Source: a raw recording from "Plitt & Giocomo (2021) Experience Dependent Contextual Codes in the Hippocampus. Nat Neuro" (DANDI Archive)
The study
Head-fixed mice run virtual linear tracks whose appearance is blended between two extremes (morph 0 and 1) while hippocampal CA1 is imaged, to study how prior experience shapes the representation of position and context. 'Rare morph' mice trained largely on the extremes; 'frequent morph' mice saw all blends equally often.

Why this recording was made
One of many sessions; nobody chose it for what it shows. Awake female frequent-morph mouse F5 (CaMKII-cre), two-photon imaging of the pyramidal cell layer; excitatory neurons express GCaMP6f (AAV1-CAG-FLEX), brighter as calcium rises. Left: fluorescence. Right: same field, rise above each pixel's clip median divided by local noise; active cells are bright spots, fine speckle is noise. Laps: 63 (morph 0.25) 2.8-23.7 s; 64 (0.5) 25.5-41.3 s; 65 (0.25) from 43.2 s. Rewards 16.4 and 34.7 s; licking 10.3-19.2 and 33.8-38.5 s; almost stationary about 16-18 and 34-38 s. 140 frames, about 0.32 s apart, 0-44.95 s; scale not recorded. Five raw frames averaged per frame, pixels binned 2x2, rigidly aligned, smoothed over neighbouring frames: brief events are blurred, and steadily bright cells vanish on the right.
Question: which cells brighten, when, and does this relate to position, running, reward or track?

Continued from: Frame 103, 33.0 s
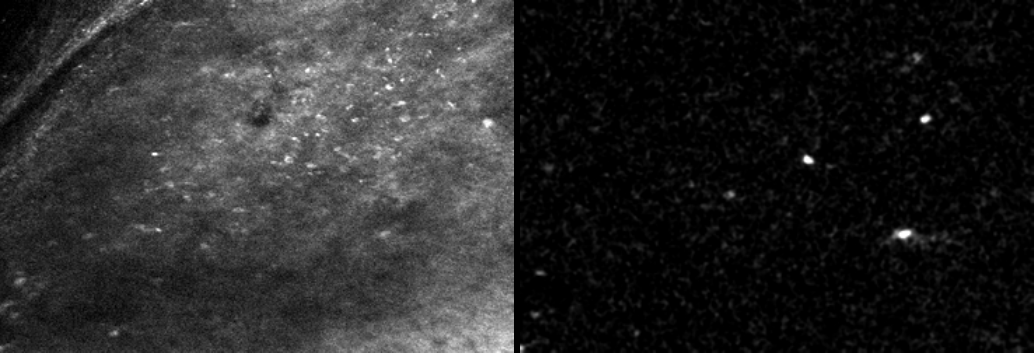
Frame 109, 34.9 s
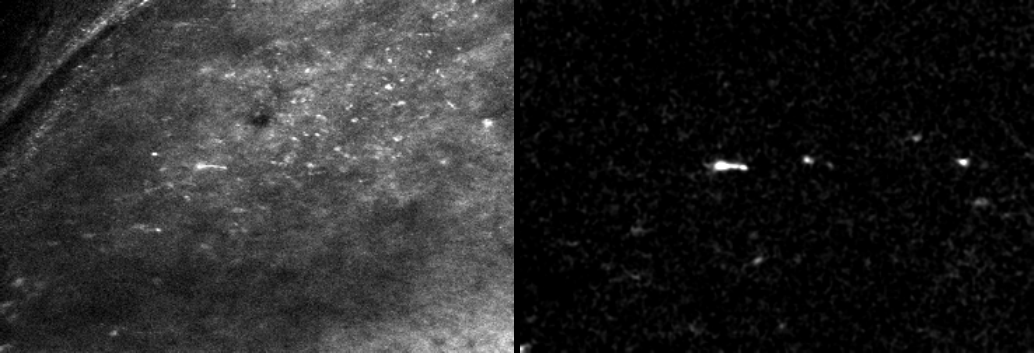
As the mouse starts licking (33.8 s), stops and receives reward (34.7 s), CA1 drops most of its running ensemble and recruits new cells. The branched neuron fades by 33.6-34.0 s, and another strong soma is lost by 34.0 s, probably as short bursts end. The neuron in the cluster dims at 33.6 s, rebrightens at 34.3-34.6 s and falls again; calcium clearance cannot produce that rise, so it probably fired twice, spanning running and stopping. A soma on the far side rises from 34.0 s and stays strong, fitting position, stopping or licking.

Near reward, a neuron with a short process appears faintly at 34.6 s and dominates by 34.9 s, also emerging in raw fluorescence. This looks like a strong burst loading soma and dendrite, but smoothing hides whether it began before delivery. It lies away from the probable vessel, where lap 63's reward-timed group remains silent. So far, reward or stopping has not recalled that group; a ripple or the different morph could explain the change.

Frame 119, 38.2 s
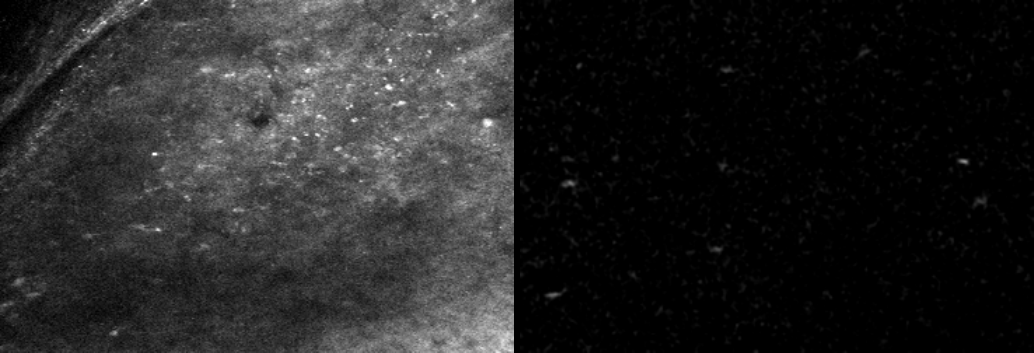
Just after reward in lap 64, with the mouse still stopped and licking, CA1 winds down to a sparse, weak ensemble. The reward-timed neuron stays strong through 35.9 s, then its process fades ahead of the soma, which lingers until 37.5 s and is nearly lost by 38.2 s. At 36.5 s the soma keeps about half its peak rise and the process only about a quarter. This steady decline fits clearance of a large calcium load, perhaps with some further firing.

Three other cells are clear at 35.6 s, dimmer by 35.9 s and absent by 36.5 s. They peak at 35.2-35.6 s with slightly staggered onsets, so they could share a ripple or reward-related input, but the smoothed frames cannot show true synchrony. The far-side soma also disappears by 36.5 s, so stopping or licking alone does not sustain it.

Well away from the probable vessel, a neuron with a small curved neighbour brightens at 35.9-36.5 s, over a second after reward. It is not a member of lap 63's vessel-side group, which stays silent, so that group is not recalled by this reward. Low activity about 3 s after reward does recur across laps, now while licking continues.

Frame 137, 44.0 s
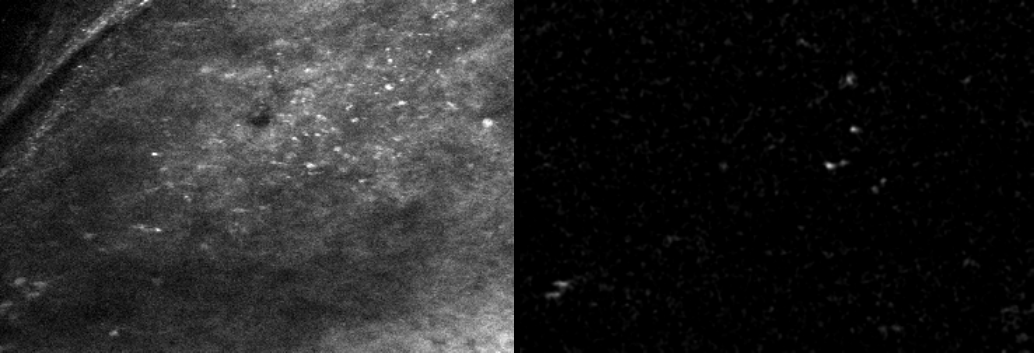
As the mouse leaves the lap 64 reward site and licking ends (38.5 s), CA1 recruits a new ensemble, ending the low-activity phase. By 38.5-39.1 s a far-side neuron is strong alongside another nearby and one below the dense cluster; by 40.1 s all have dimmed sharply or vanished. The two far-side cells are not new: both had brightened at 34.0-35.6 s as the mouse arrived, and both went quiet while it stood still. The mouse barely changed place between these bouts (about 328-336 cm, then about 350 cm), so place fields silenced by immobility would explain the pair of bouts neatly, though slowing and starting could each drive them too.

Near-silence at 41.1 s, just before the lap ends (41.3 s), contrasts with the activity approaching lap 63's end. Yet one neuron, strong at 42.0 s and still bright at 43.0 s, is the cell that was bright at 21.3-23.6 s as lap 63 ended. It starts just after the lap end now and about 2.5 s before it then, so the end of the track or the wait between laps may recruit it in both morphs. An adjacent pair joins by 43.0 s; its stronger member has dimmed more than its partner by 44.0 s, so these are probably two cells. The partner is the soma that was also strong before lap 64.

One edge cell returns by 43.0 s, around lap 65's start: the second edge cell of lap 63's start, silent throughout lap 64. Another edge cell, seen at lap 64's start and again at 38.5 s, joins weakly, while the strongest edge cell of lap 63 stays dark. One matching cell hints at context dependence at most; inter-lap state or chance remains possible.

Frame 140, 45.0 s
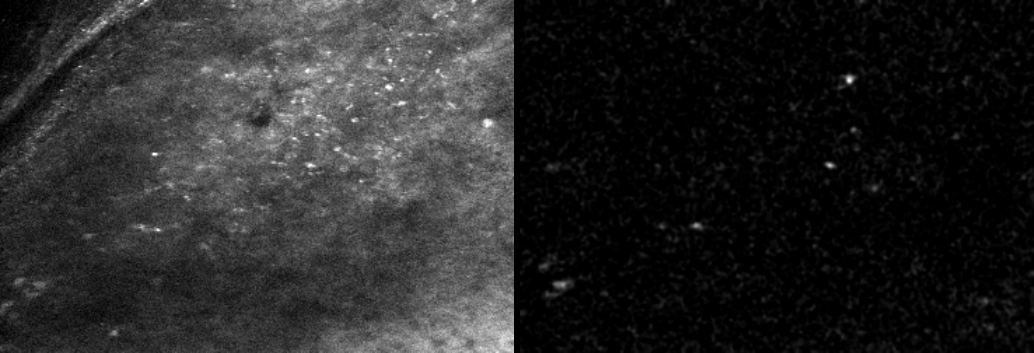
As lap 65 (0.25 morph) gets under way, CA1 recruits a new neuron while the between-lap ensemble thins. A soma at the far side of the dense cluster, weak at 44.0 s, becomes the strongest by 44.3 s with a short process beside it, and holds until 44.6 s before dimming slightly, as a burst would do. Another active cell, the soma also seen before and during lap 64, stays on while its small neighbour vanishes by 44.3 s, and two others fade. Two aligned spots between the cluster and the edge group appear at 44.6 s, and one strengthens by 45.0 s. The stronger one lies where a soma fired just before lap 64 and again near 39.8 s, so it is probably that neuron firing rather than tissue movement, although speckle rises here too.

The edge group stays weakly active. Only one of its bright members also fired at the start of lap 63, and the strongest edge cell of that start is still dark, so the two 0.25 starts share one cell rather than an ensemble. Two 0.25 laps against one 0.5 lap cannot establish context coding. Overall, activity follows a changing sequence that neither reward, licking nor stopping alone explains; position tuning is plausible but unproven.

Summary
CA1 pyramidal neurons combine entorhinal and CA3 input under local inhibition. GCaMP6f reports their spiking, especially bursts, as calcium transients. Only a few neurons stood out at any moment, and the active set kept changing. Edge neurons were active before and around the start of lap 63 (0-9 s). Scattered cells then took over in turn as the mouse ran toward reward (4-15 s), and one of the edge cells returned as it slowed (15-16 s), beside a new one. A compact group beside a probable vessel fired around reward (16.5-18.1 s), and a lull followed near 19.4 s.

New cells marked the end of lap 63 (about 21-25 s), and mostly others filled lap 64. A branched neuron was active near 33 s. A different neuron dominated reward at 34.9 s, and activity was low again by 38.2 s. One edge neuron from lap 63's start returned from about 43 s, around the start of lap 65. Transients often ended within one to two seconds, consistent with short bursts. Others lasted several seconds, probably through continued firing.

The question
Partly. The movie shows which cells brighten and when, but not what drives them. Different cells fire during running, stopping and reward, so no single behavioural state holds one set active.

Of about 78 sites that were strong in lap 63 or lap 64, only five were strong in both. Two of those fired in similar stretches of track: the elongated neuron (about 155-195 and 165 cm) and an edge cell (about 65-120 and 55 cm), both weaker in the 0.5 morph. Across all active sites, activity matched somewhat better between the laps by position (mean correlation 0.15, against 0.01 when cells are shuffled) than by time since lap start (0.09). But steadily bright, inactive spots gave 0.09 by position too, so tissue movement or neuropil explains part of it. Position tuning is favoured weakly. Another mouse repeating the same track twice showed a clear match, so such repeats can be detected this way.

Reward recalled no vessel-side cell. Two far-side cells fired on arrival at the lap 64 reward site, fell silent during the stop and fired again on leaving, as place cells gated by movement might. Context coding cannot be judged: one edge cell was active near both 0.25 starts and silent in the 0.5 lap, but other edge cells broke that pattern. Many aligned laps per morph are needed.

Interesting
1. Some cells came back repeatedly. One neuron was bright at the end of lap 63 (21.3-23.6 s) and again just after lap 64 ended (41.7-43.7 s), with a briefer bout at 10.0-10.3 s. A soma near the dense cluster fired at 3.9, 9.4, 25.2, 30.4-32.3, 39.8-40.1 and 43-45 s. The first may mark the track's end or the wait between laps; the second could have several fields or fire unreliably. I am confident of their identity, because locations match in both views, but not of the cause. Position-binned activity over many laps would test this.

2. Neurons beside the probable vessel rose and fell together around reward (16.5-18.1 s), but no such group appeared at 34.7 s. A sharp-wave ripple could recruit them; in other work different ripples recruit different CA1 assemblies (PMC9640218), so one reward need not repeat another. One cell with its dendrite could look similar. Confidence is low. Simultaneous field recording and faster imaging would help.

3. Processes brightened with somata and faded first (3-5, 24-25, 33 and 35-37 s), even when each is scaled to its own peak: in the first, the far process is near baseline at 4.5 s with the soma at half. This suggests bursts invading dendrites, with thin branches clearing calcium faster, although later spikes that fail to invade the branches would look the same. Confidence is moderate for invasion and for the faster fall, low for its cause. Fast imaging of sparsely labelled cells could separate these.

